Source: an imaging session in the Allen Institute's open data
# Two motor cortex neurons that keep opposite hours

A mouse was asked to earn water with one neuron in its motor cortex and then, minutes later, with another. The first neuron had been lively while the mouse rested, and it stayed silent for as long as it controlled the water. The second had been almost silent at rest, and it was bursting every few seconds before it controlled anything. When the mouse later stopped working for nearly three minutes, the two traded places again.

The experimenter's note reads "pretty bad session - mouse not motivated", and there is no sign of learning in it. But the mouse appears to have drifted out of the task and back twice while the same cells were watched. Among these cells, giving up did not bring silence. A few neurons shut down, and a few that had been busy at rest carried on or grew busier. Both times, the handover took about a minute in one direction and a few seconds in the other.

## The circuit and the experiment

The cells are excitatory neurons 150 µm deep in primary motor cortex, in upper layer 2/3, of a female mouse aged five and a half months. Neurons in this layer combine sensory, thalamic and frontal input, excite one another, and feed the deeper cells that send commands out of cortex. Here they carried the calcium indicator jGCaMP8s, and 21 cells, hand-picked before the task began, were followed at 30 frames per second.

In this brain-computer interface task, one cell's fluorescence sets the speed of a motorised water port. Each trial opens with the port withdrawing and a tone sounding. If the cell brings the port within reach in 10 seconds, the trial is a hit, and a lick releases water. The next trial then starts two seconds after the cell has fallen quiet. Mice typically raise the chosen cell's activity over tens of trials while most neighbours change little (Daie and colleagues, 2026, preprint). How much training this mouse had already had is not recorded.

The session comprised 4.3 minutes of rest, in which over a third of the frames are missing, a first block of 14 completed trials, and a second block of 46 trials with a new controlling cell. The port's drive followed the designated cell in each block, which confirms that behaviour and imaging line up to within about a quarter of a second.

Activity is given as ΔF/F, the fractional rise in fluorescence over baseline, and a cell counts as "active" when its half-second average exceeds 0.5. By that standard the population was sparse. The median cell was active 1.8% of the time, eight cells were active less than 1% of the time, and five supplied 78% of all active time. The p values for neural activity compare it with the same recording shifted in time.

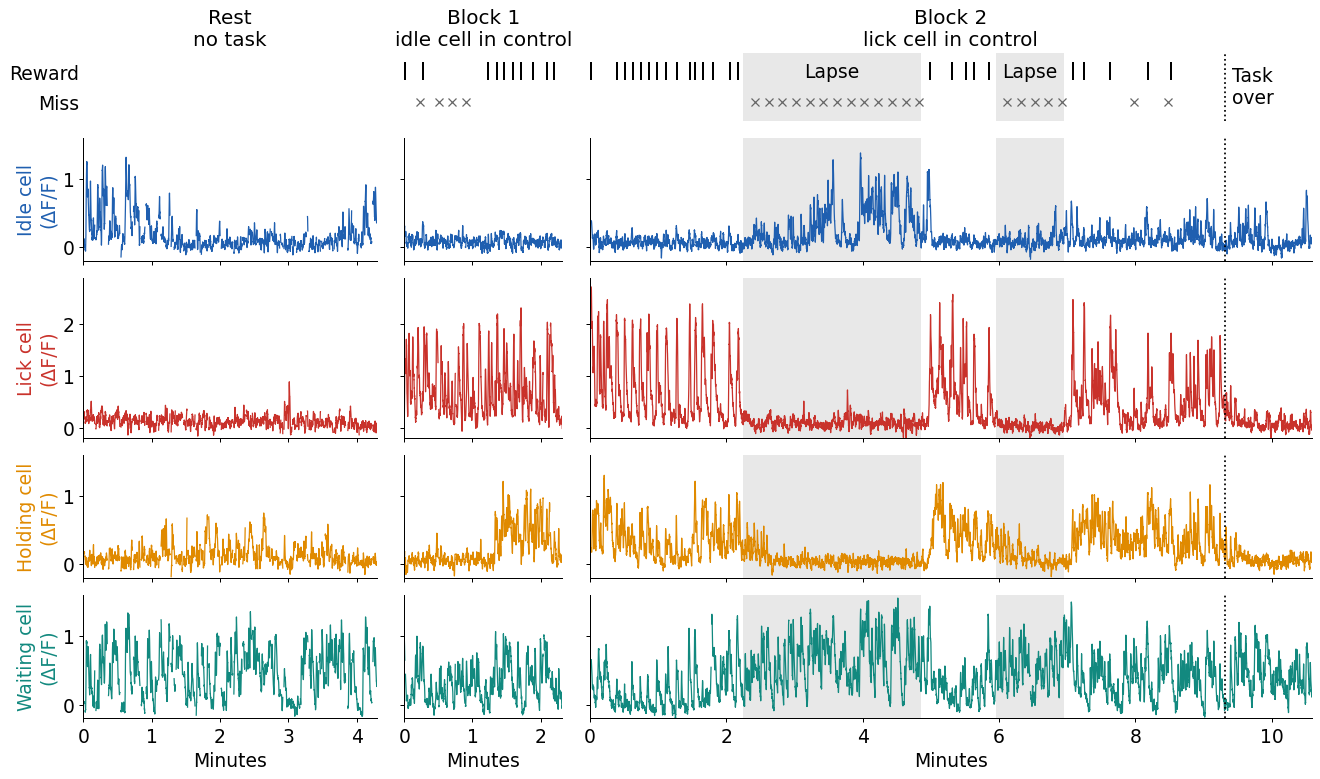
Four cells carry the story, and their names are only descriptions. The idle cell controlled the port in block 1 and the lick cell in block 2. The holding cell stayed on between rewards. The waiting cell was busiest when no rewards were coming. Grey bands mark two long runs of misses, called lapses here. The rest of block 2's trials are called working periods. Imaging ran on for over a minute after the task ended, at the dotted line.

## 1. The first controlling cell is active mainly when the mouse is not working

The idle cell was active for 12% of the rest period, with peaks reaching 1.2. In block 1 it was never active, and its largest excursion was 0.37. It had not died or drifted out of focus. In the long lapse of block 2 it returned, from the same baseline brightness as in block 1, with peaks reaching 1.3.

Across both blocks, it was active 0.6% of the time within 30 seconds of a lick and 22% of the time once a minute had passed without one (p = 0.01). Most of that evidence comes from the long lapse, since it was active for only 1% of the short one. The cell also fell almost silent for 170 seconds during rest, so absence of work permits its activity without guaranteeing it.

Surprisingly, the mouse still won 10 of 14 trials in block 1. The threshold for moving the port lay only 11% above the cell's median brightness, and was then lowered to 3%, after which the last seven trials were all won. Small ripples were enough, and they were largely shared across the field. The average of the other 20 cells identified the moments of port drive almost as well as the idle cell itself: 0.79 against 0.83, on a scale where 0.5 is chance and 1 is perfect. These rewards were probably earned by noise and by the glow of surrounding axons and dendrites, although a few unresolved spikes cannot be excluded.

Why the cell shuts off is unknown. It could be inhibited by interneurons recruited during work, or it could depend on a posture or movement that the mouse abandons when it drinks.

## 2. The second controlling cell already had the burst it needed

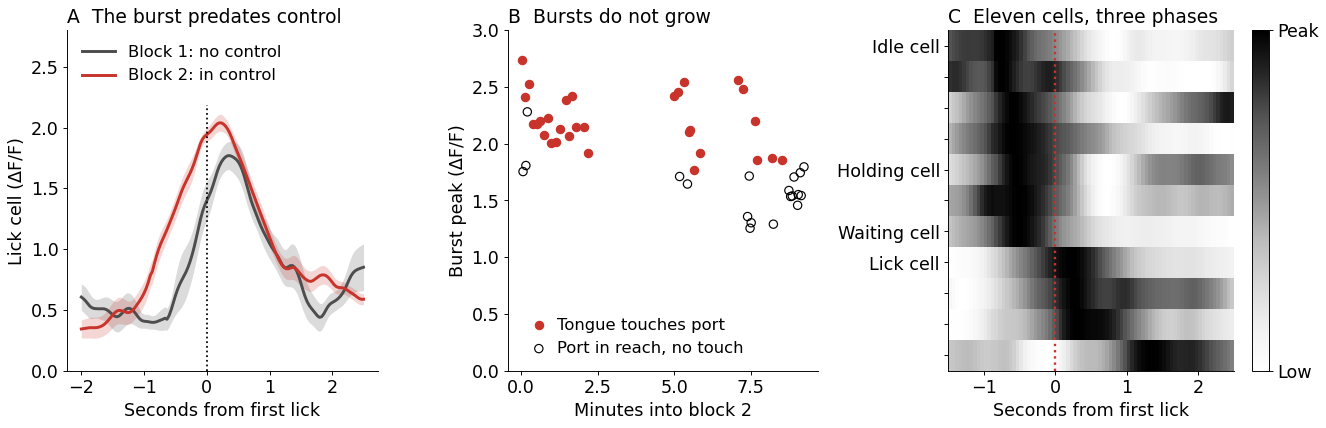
The lick cell produced one small burst during rest. In the 2.3 minutes of block 1, when it had no influence on the port, it produced 24 larger ones. It rose around all ten rewards (p < 0.001), reaching half its peak a median of 0.2 seconds before the tongue touched the port (panel A).

Once this cell was given control, success was immediate. Each of the first eight trials was won in under a second, with a median of 0.48 seconds. Measured against a common baseline, the burst at reward was modestly larger than in block 1, 2.2 against 1.9, but it was that large from the first trials. It also began earlier relative to the lick, as it had to now that it fetched the port.

From about trial 13 the port was made roughly four times less sensitive. The cell did not compensate: its peak averaged 2.22 before the change and 2.15 afterwards. Instead, bursts shrank within each run of successes and recovered during the pauses (panel B). They fell from 2.4 to 1.9 over the five rewards of the second run and from 2.6 to 1.9 over the five of the third. Bleaching would not reset in this way, whereas waning vigour or cellular adaptation could.

The likeliest explanation for the instant success is that the port had been connected to a neuron already involved in trying to drink. The mouse had only to go on doing what it did in block 1.

## 3. The burst belongs to a sequence around licking, but needs neither water nor touch

Eleven of the 21 cells were clearly modulated around the first rewarded lick (each p < 0.01, with a swing above 0.15 after removal of shared background). In block 2 they fell into three phases (panel C). Seven peaked 0.5 to 0.8 seconds before contact. Three, including the lick cell, peaked 0.2 to 0.3 seconds after it. One peaked at 1.3 seconds, as drinking ended. The idle cell's place in the early group comes from a few rewards, chiefly those that ended pauses.

These time courses were broadly similar in block 1 (median correlation 0.83), especially for the four later cells. The early group was less consistent there and peaked only about 0.1 seconds before contact, so its long lead in block 2 probably includes the wait for the port to arrive. The lick cell's two partners tracked it closely in block 2, with correlations of 0.77 and 0.73. Their frame-to-frame noise was nearly independent, so they were not duplicate views of one cell.

Fresh water was unnecessary for the burst. Five bouts of licking that released no new reward came with full-sized peaks of 1.9 to 2.5, although a drop may have remained on the port. Contact was not strictly necessary either, since 19 bursts occurred with the port in reach and no touch. These were smaller than bursts with contact, 1.6 against 2.2, and briefer, 0.7 against 1.5 seconds at half height. The brain shifted about 2 µm during bursts with contact and not measurably during the others, so movement of the tissue is unlikely to produce the signal. In the final trial the port sat within reach for 35 seconds, the cell burst nine times, and the mouse never collected its water.

Motor cortex neurons that encode licking are well established (Mayrhofer and colleagues, 2019, in the tongue and jaw area). My guess is that this cell takes part in starting a mouth movement, and that feedback from a completed lick prolongs its burst. Bursts without contact might be abandoned attempts or licks that missed. The cell could equally be tied to a forelimb or postural movement that accompanies drinking.

## 4. During lapses the busiest cells return to their resting pattern

Block 2 yielded 26 hits in 46 trials, and they came in streaks. A hit followed 21 of 25 hits but only 4 of 20 misses. The two lapses, of 13 and 5 trials, left the mouse without water for 169 and 74 seconds. The first began three trials after the port was made less sensitive, which may have provoked it. Yet these were not narrow failures against a harder rule. The lick cell produced no full burst in any of the 18 trials. That the mouse had stopped trying is an inference from this silence, because licks cannot register while the port is out of reach.

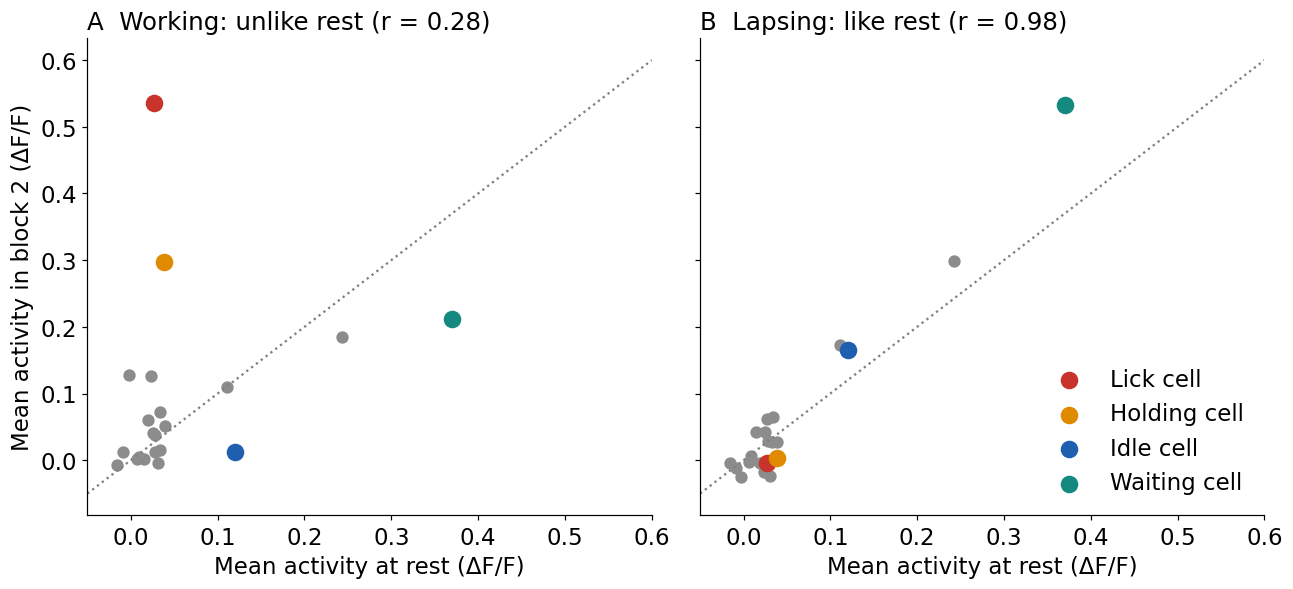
The number of cells active at a given moment fell only from 1.7 while working to 1.4 in lapses. Their identity changed far more. The lick cell dropped from 46% active time to 0.2%, which is nearly true by definition. But cells with no control over the port changed too. The holding cell dropped from 33% to 1.4%, and the lick cell's two partners, which were rarely active away from licks, from 12% to almost zero. The waiting cell rose from 25% to 60%, the only reliable increase. Each of these four changes stood out individually (p between 0.006 and 0.04, uncorrected for the number of cells).

The resulting pattern was one these cells had shown before the task began. Across cells, mean activity above the shared background in lapses correlated with that at rest at 0.98, against 0.28 for working periods (p = 0.01 for the difference). A handful of busy cells carry this result. Without both controlling cells and the two most active others the contrast was 0.82 against 0.33, and without one more it shrank to 0.43 against 0.28. Licking explains part of it: working periods with the seconds around licks left out resembled rest at 0.51.

Drift and background glow are poor explanations. Cells changed in opposite directions, the changes reversed twice, and they were nearly unaltered after allowing for brain position, elapsed time and shared fluorescence.

The state was visible before a trial began. The difference between rest and block 1, in the 19 cells that never controlled the port, predicted 71% of block 2 outcomes from activity before the tone. However, simply expecting the previous outcome to repeat scored 82%. These cells mainly reflected whether the mouse had just been drinking, and gave little warning of when that would change.

## 5. Trial timing still reaches two cells during lapses

On trials following a hit, the lick cell rose by 0.71 around trial onset and the holding cell by 0.23, from a starting point kept low by the rule that such trials wait for the lick cell to fall quiet. In lapses those rises vanished, to 0.02 and 0.03. Yet the waiting cell and one other busy neuron still rose, by 0.20 and 0.27, against 0.30 and 0.42 after hits (p = 0.01 and p < 0.001 within lapses, for the best two of 21 cells). About half of this rise preceded the tone, so it may reflect the regular rhythm of trials as well as hearing. Either way, these two cells kept some track of the trials while the licking phase of the sequence was absent.

While the mouse was working, the burst did not always wait for a cue. In 8 of the 16 later trials won within two seconds, it began before the port had even withdrawn. That need not mean anticipation, since the cell's ordinary rate of bursting would supply about six such cases. In the other eight it began within about a quarter of a second of the withdrawal, where chance would supply about one, so the start of a trial can evidently trigger it.

This suggests a reason for the streaks. After a hit, the port retreats from the mouth, which could prompt the mouse to reach for it, fire the lick cell and bring it straight back. After a miss the port usually has little distance to retreat. Fast wins followed 15 of 25 hits and just 1 of 20 misses. The loop remains a guess, because slowly changing motivation would produce the same counts.

## 6. In both lapses the cells left work slowly and returned abruptly

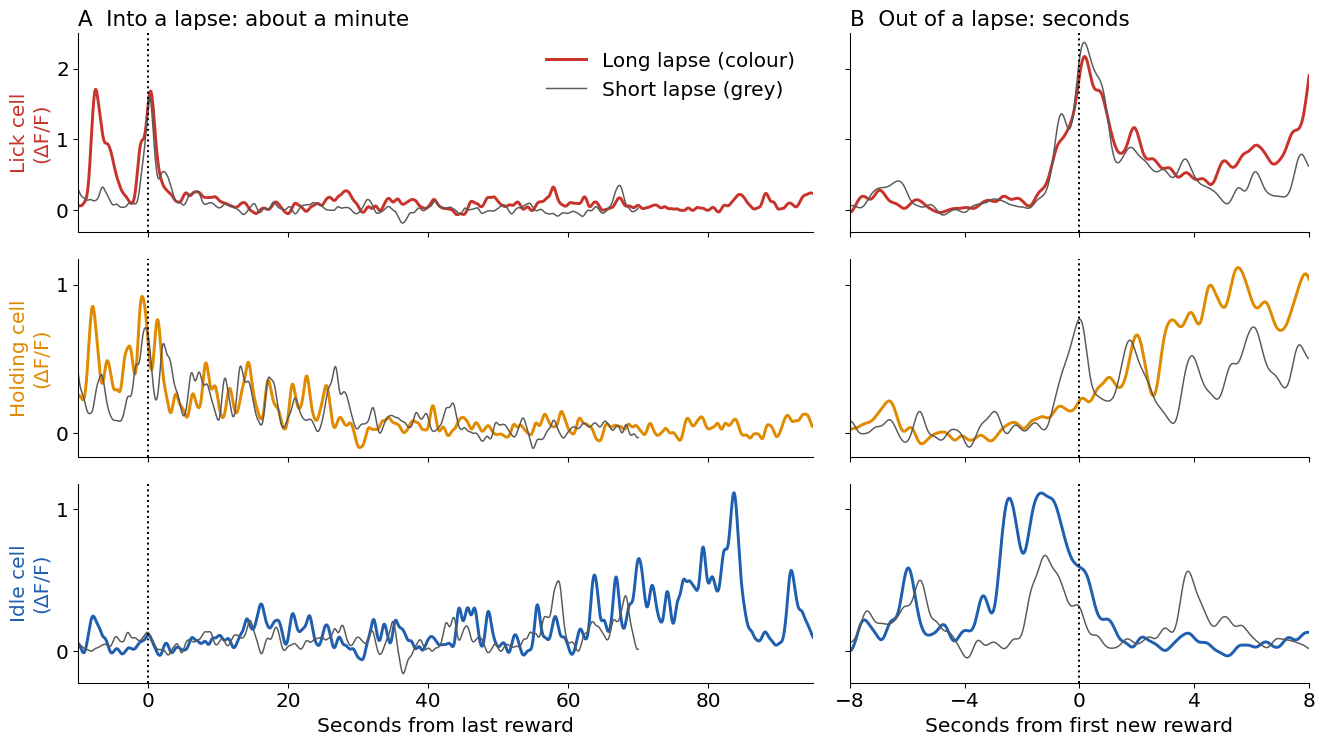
Both lapses unfolded in the same order (panel A). The lick cell stopped after its last rewarded burst. The holding cell went on producing transients every few seconds, and faded to baseline 28 and 31 seconds after the last reward. The idle cell first became active at 64 and 59 seconds, strongly in the long lapse and only for a moment in the short one. The holding cell's individual fluctuations lasted only about half a second, so its long tail reflects renewed firing and cannot be lingering indicator signal.

The return was roughly ten times faster (panel B). Both times, the idle and waiting cells flared in the two to three seconds before the reward, and the lick cell took off 0.9 seconds before it. Within two seconds after the reward the idle cell was back at baseline, although it flickered again after the short lapse. Within about four seconds the holding cell was fully on. The first rewarded burst after each lapse was full-sized. The first return may have had help, because the experimenter had lowered the threshold for moving the port by 10% in the preceding minute.

This order is not a fixed timer set by reward. The holding cell stayed almost silent through the first 80 seconds of block 1, despite three rewards and many lick-cell bursts, and then switched on for the rest of the block. At rest, with no rewards at all, it produced weaker transients, mostly during the idle cell's long silence. And in the final trial the order broke down. The idle cell became active 16 seconds after the last reward and flickered alongside the lick cell's touchless bursts, while the holding cell stayed on for about 50 seconds, until the task ended. The two controlling cells can therefore be active together.

A slowly decaying input that is quickly restored by action or reward would fit the two lapses. Neuromodulators are candidates. In other work, serotonin neurons of the median raphe are necessary for mice to stay engaged in tasks (Ahmadlou and colleagues, 2025). Nothing here identifies the source, and a gradual relaxation of posture could look the same.

## What this session does and does not show

In this one mouse, several upper-layer motor cortex neurons had strong preferences for working or resting, and the controlling cell was useful only when its preferred state was present. Rest was a poor guide to which cell that would be. That matters because the published protocol favours cells with substantial activity and sets their thresholds from a spontaneous period (Daie and colleagues, 2026). Hit rate was also a poor guide: a silent cell with a lenient threshold scored 71%, and a vigorously bursting one 57%.

The evidence rests on two lapses and 21 selected cells, so the fractions do not describe layer 2/3 as a whole. Picking cells before the task may have favoured those active at rest, and the wider population could be quieter in lapses than this sample. The mouse sat in a tube, the videos of its face were not examined, and there were no cell positions from which to judge spatial clustering. Licks per reward fell from 6.8 to 5.6 to 4.2 across the three runs of success, as expected if thirst was fading. Whether the cells follow motivation itself or the movements that come with it remains open.

